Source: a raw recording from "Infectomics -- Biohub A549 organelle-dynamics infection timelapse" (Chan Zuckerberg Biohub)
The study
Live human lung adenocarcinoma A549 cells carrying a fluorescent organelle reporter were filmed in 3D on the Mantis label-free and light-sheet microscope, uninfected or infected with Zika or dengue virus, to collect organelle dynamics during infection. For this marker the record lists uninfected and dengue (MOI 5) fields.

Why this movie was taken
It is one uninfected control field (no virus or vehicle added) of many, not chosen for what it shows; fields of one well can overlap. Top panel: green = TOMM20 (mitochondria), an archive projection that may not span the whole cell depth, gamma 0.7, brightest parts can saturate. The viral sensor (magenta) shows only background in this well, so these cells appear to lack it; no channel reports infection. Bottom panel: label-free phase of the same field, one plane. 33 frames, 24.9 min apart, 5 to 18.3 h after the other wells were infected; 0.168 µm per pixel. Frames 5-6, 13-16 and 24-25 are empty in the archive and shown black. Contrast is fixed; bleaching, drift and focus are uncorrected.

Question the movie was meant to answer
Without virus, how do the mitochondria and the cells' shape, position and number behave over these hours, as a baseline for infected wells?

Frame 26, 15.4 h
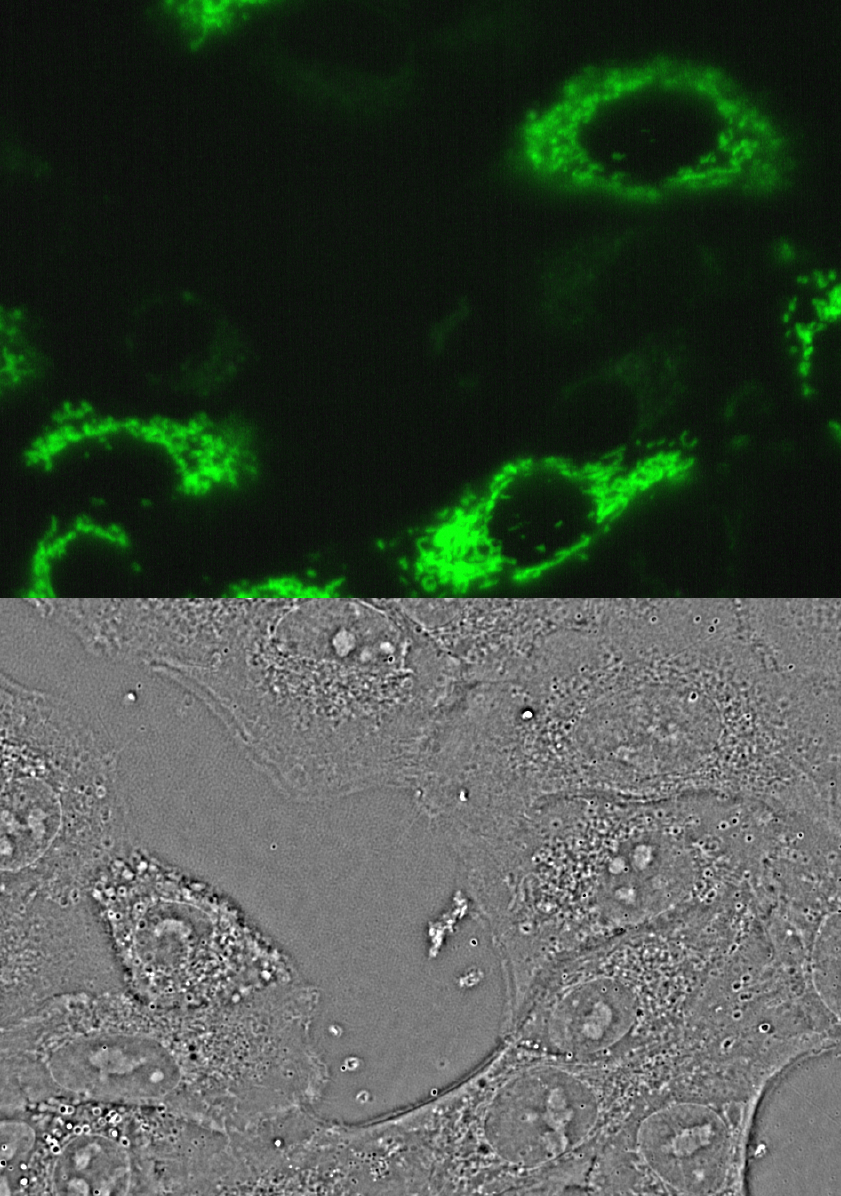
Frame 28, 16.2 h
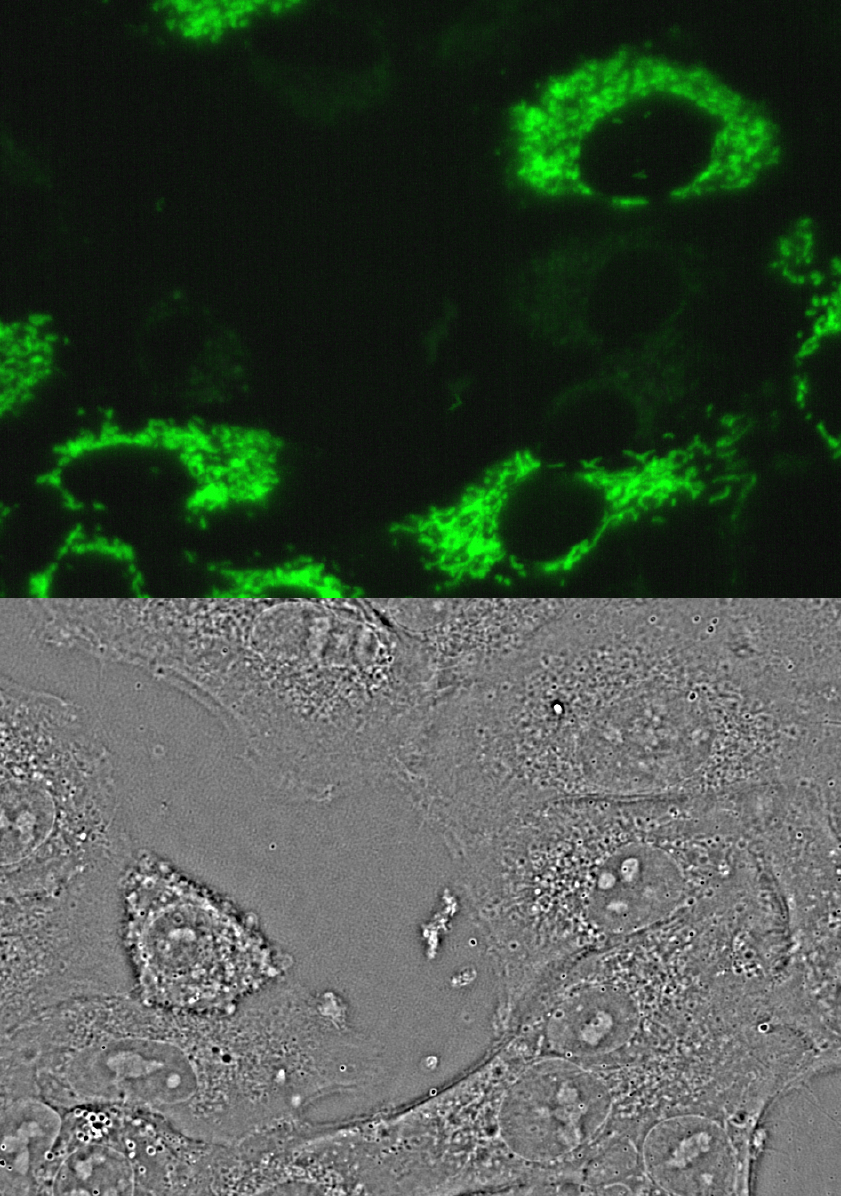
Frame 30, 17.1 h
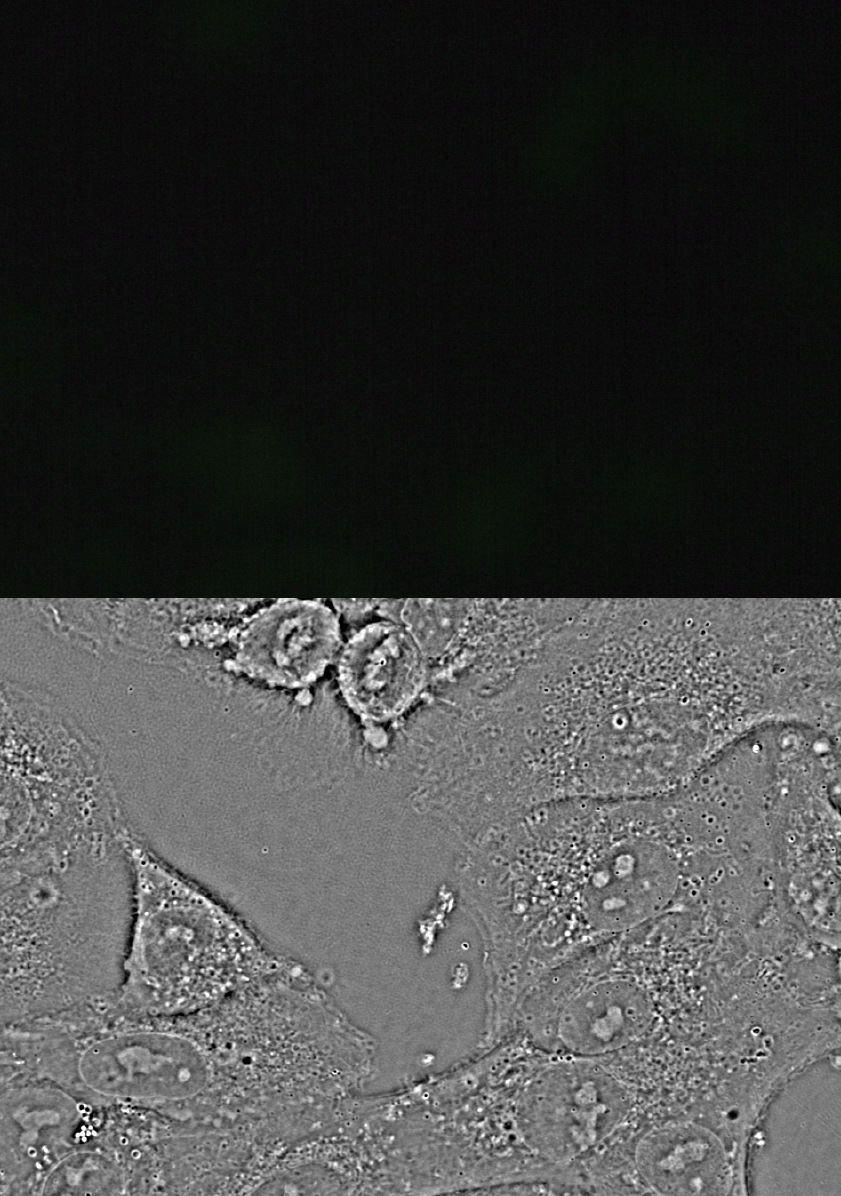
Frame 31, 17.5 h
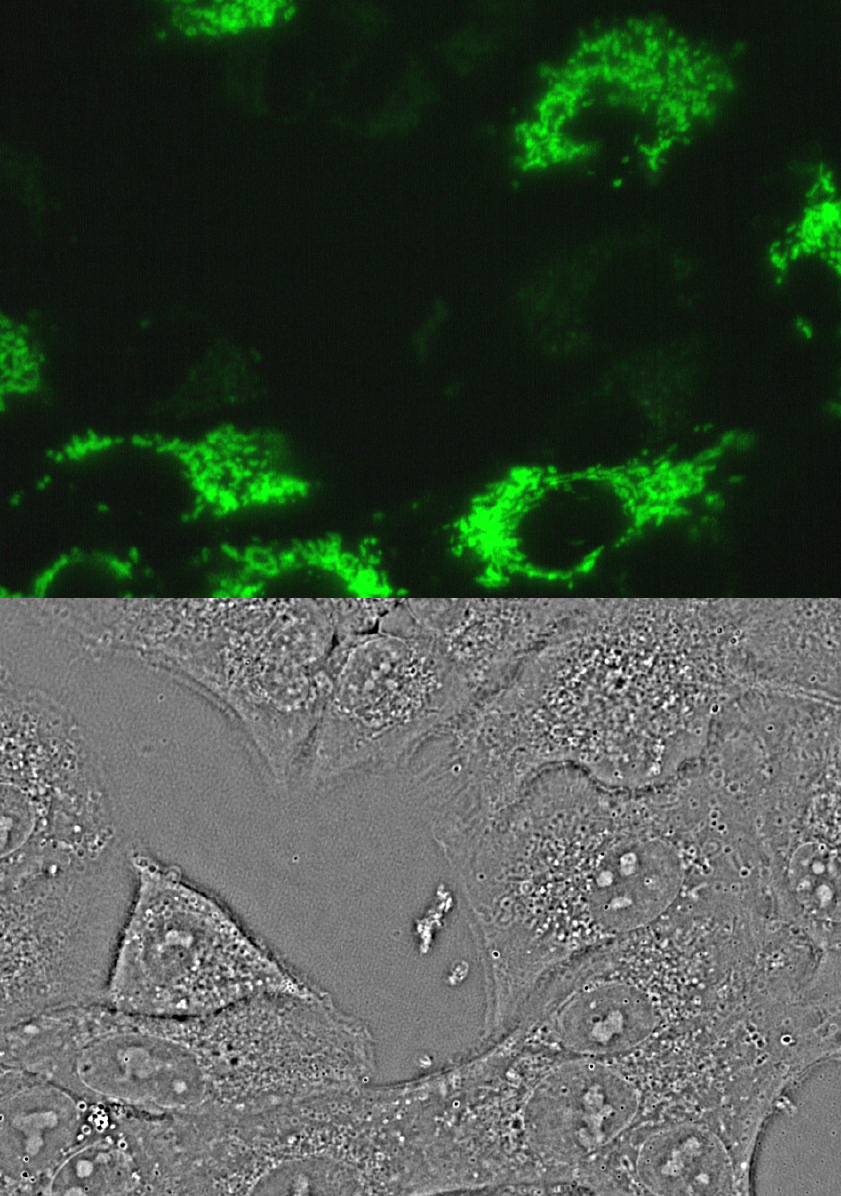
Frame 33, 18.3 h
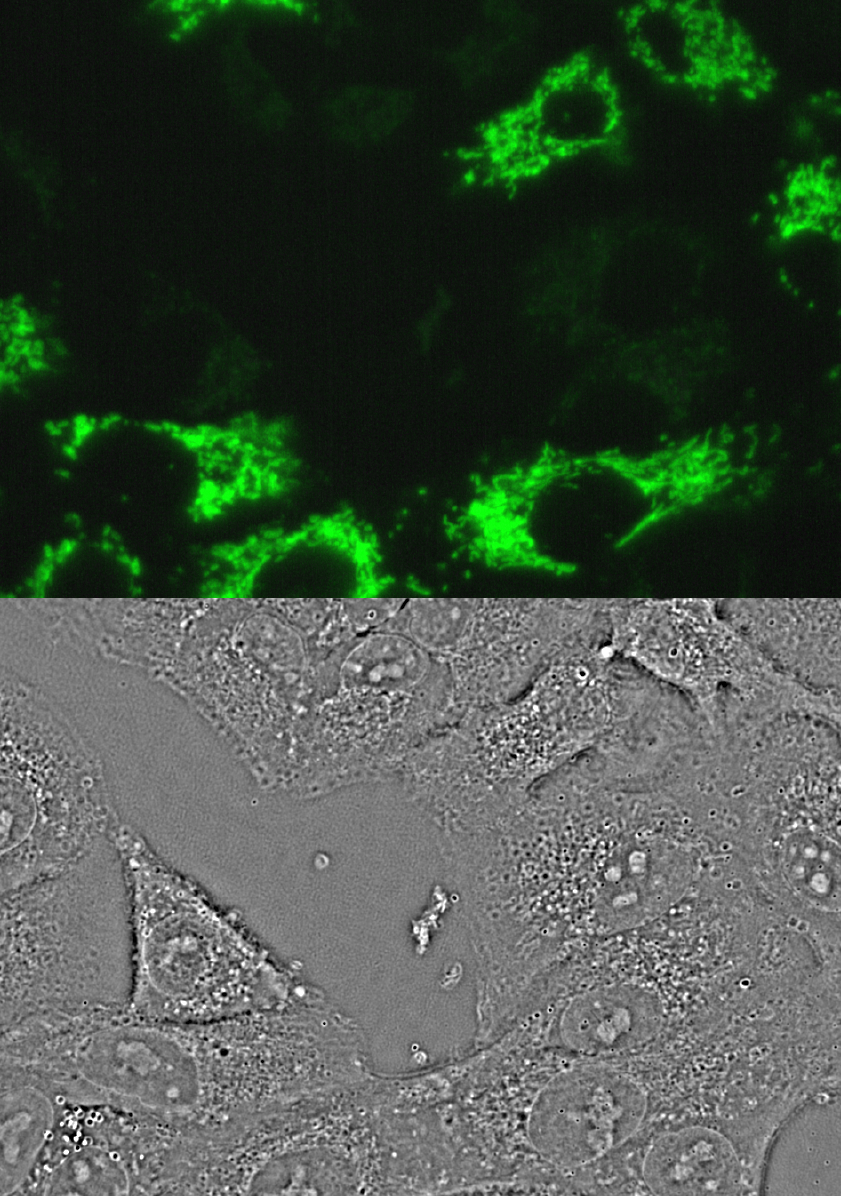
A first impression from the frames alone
TOMM20-positive spot in the foot of a long tether during probable mitotic rounding, at a place one daughter network reaches 25 min later. Seen: at 17.9 h the bright cell is compact and held by two long tethers. The left tether ends in a fan-like, ruffled foot well away from the cell body. A small isolated TOMM20 spot lies at about the foot's position, although the main network is a ring in the cell body. At 18.3 h two bright networks are present, and the lower-left one extends along the former tether line to about that place. Known: rounding cells can keep adhesive remnants that guide daughter respreading, but mitochondria are usually drawn toward the cell body. Inference: a mitochondrion may have been left in the adhesive foot, keeping a distal outpost that one daughter reoccupies. Alternatives are autofluorescence or scatter (the debris in the gap also gives weak signal), a mitochondrion from a neighbour, or passing debris.

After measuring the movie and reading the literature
Stray mitochondria in a dividing cell's tether foot
In one lung cancer cell rounding up to divide, a small patch of mitochondrial label sat far from the cell body in the foot of a thin tether, and 25 minutes later one daughter cell had spread over that spot; this was seen in one cell and one frame, and passing debris is not fully excluded.

Three tests that the claim needs cannot be run: there is no z-stack, no second mitochondrial marker, and no frame between 17.9 and 18.3 h. A fourth, whether the material had stayed in place, came out against it.

What is seen, in one cell: a bright TOMM20 cell at the upper right is flat at 17.5 h, compact on two long tethers at 17.9 h, and replaced by two bright, nucleated cells at 18.3 h. Signal in that window is nearly unchanged (1.32e7 and 1.31e7), as a division would give. At 17.9 h a fuzzy patch about 4 µm wide, peak 116 over background 20, lies in the fan-shaped foot of the left tether. Correcting for a rough channel offset of about 11 px keeps its centre in the foot. It carries about 2% of the visible cell's signal.

Is it mitochondria? Probably, about 70%. The right tether of this cell also bears isolated puncta, one about 17 µm from the body, so label beyond the body occurs in 2 of 2 tethers. Debris-like blobs give about 0.003 per foot-sized area per frame in this movie and up to 0.012 elsewhere, a post hoc rate. Against it: the patch is blurred, as wide as debris, and not separated from debris by the magenta channel; debris can lack a phase partner; and smaller, fainter puncta touched the same outline in frames 3, 7, 18 and 19, before any tether. The fluorescence is a projection, so an object above the foot could appear to lie in it.

The outpost claim is narrower than written. The site was at background from 15.4 to 17.5 h, with the network edge about 6 µm away. Material moved outward, or the lamella carried it; it was not resident. One daughter covers the site at 18.3 h, but daughters are known to respread along retraction fibres (PMC7614879) and mitochondria to move outward at the end of mitosis (PMC4538849). Fusion with that daughter, mechanism and consequence are untested.

Repetition: 0 of 5 other movies. About six bright rounded cells lacked such a spot, but none had a tether foot; the one similar tether belongs to a cell too dim to show it.

No paper comes with the record. Ten searches and six papers read in part gave no report of mitochondria in a mitotic tether foot; migrasomes of migrating cells can hold mitochondria (PMC11349668). What remains new is one suggestive case, needing the raw z-stack and 1-2 min imaging with a membrane marker.

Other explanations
1. Passing or attached fluorescent debris, about 20%. For: fuzzy green blobs cross cell-free areas (main frames 3, 18, 19, 21, 27; other3 frame 25; other5 frame 17), some with no matching phase particle or no red signal; the patch is seen once and its width is in the debris range. Against: low chance rate; no debris-like phase object at the spot.

2. A neighbour's mitochondria, about 5%. For: cells lie close by. Against: the near dim cell measured has mean 5 above background; the spot has 54.

3. Other label accumulation (autofluorescent vesicle, migrasome-like body, free reporter), about 5%. For: fuzzy shape, no second marker. Against: the rest of the foot and the shaft are at background.

4. Projection artefact alone, <2% for creating the signal. But projection could place something lying above the foot onto it, which is part of rival 1.

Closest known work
PMC7614879 (opened, passages) is the nearest: mitotic cells keep retraction fibres, and daughters respread along them into the mother's footprint. Same: tether and respreading. Different: no mitochondria in the passages read.

PMC4538849 (opened, passages): Miro/Cenp-F carry mitochondria toward the daughter periphery at the end of mitosis. Different: no isolated distal cluster during rounding in the passages read.

PMC11349668 (opened, passages): migrasomes on retraction fibres of migrating cells can carry damaged mitochondria out. Different: migrating cells; expelled rather than met by a daughter.

PMC4228054 and PMC8186483 (opened, passages): Myo19 in mitochondrial partitioning and cell-matrix adhesion; no tether foot in the passages read.

PMC8595210 (opened, passages): review of mitochondria in mitosis; the search term 'retraction' gave no relevant passage.

PMC4610218 (abstract only): not opened.

Left as new: only a mitochondrial cluster in the foot of a mitotic tether, n = 1.

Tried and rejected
- "Left in place": the site was at background in frames 26-31, so the mitochondria were not already resident there.
- Magenta channel as an autofluorescence control: it rises for some debris (z 5-15), not for others (z near 0); the spot's z of 1.8 does not decide.
- Blob width and halo: r50 9 px, r10 18 px, within the debris range.
- Looser isolated-spot detection was swamped by dim cells; a stricter version gave the chance rate.
- Earlier occupancy of the outline: faint small puncta in frames 3, 7, 18, 19; frame 12 is the main network's glow.
- Other mitotic cells: none comparable and bright.
- A fuzzy bright patch near (803,127) in frame 33, close to the former right tether, was seen but not identified.

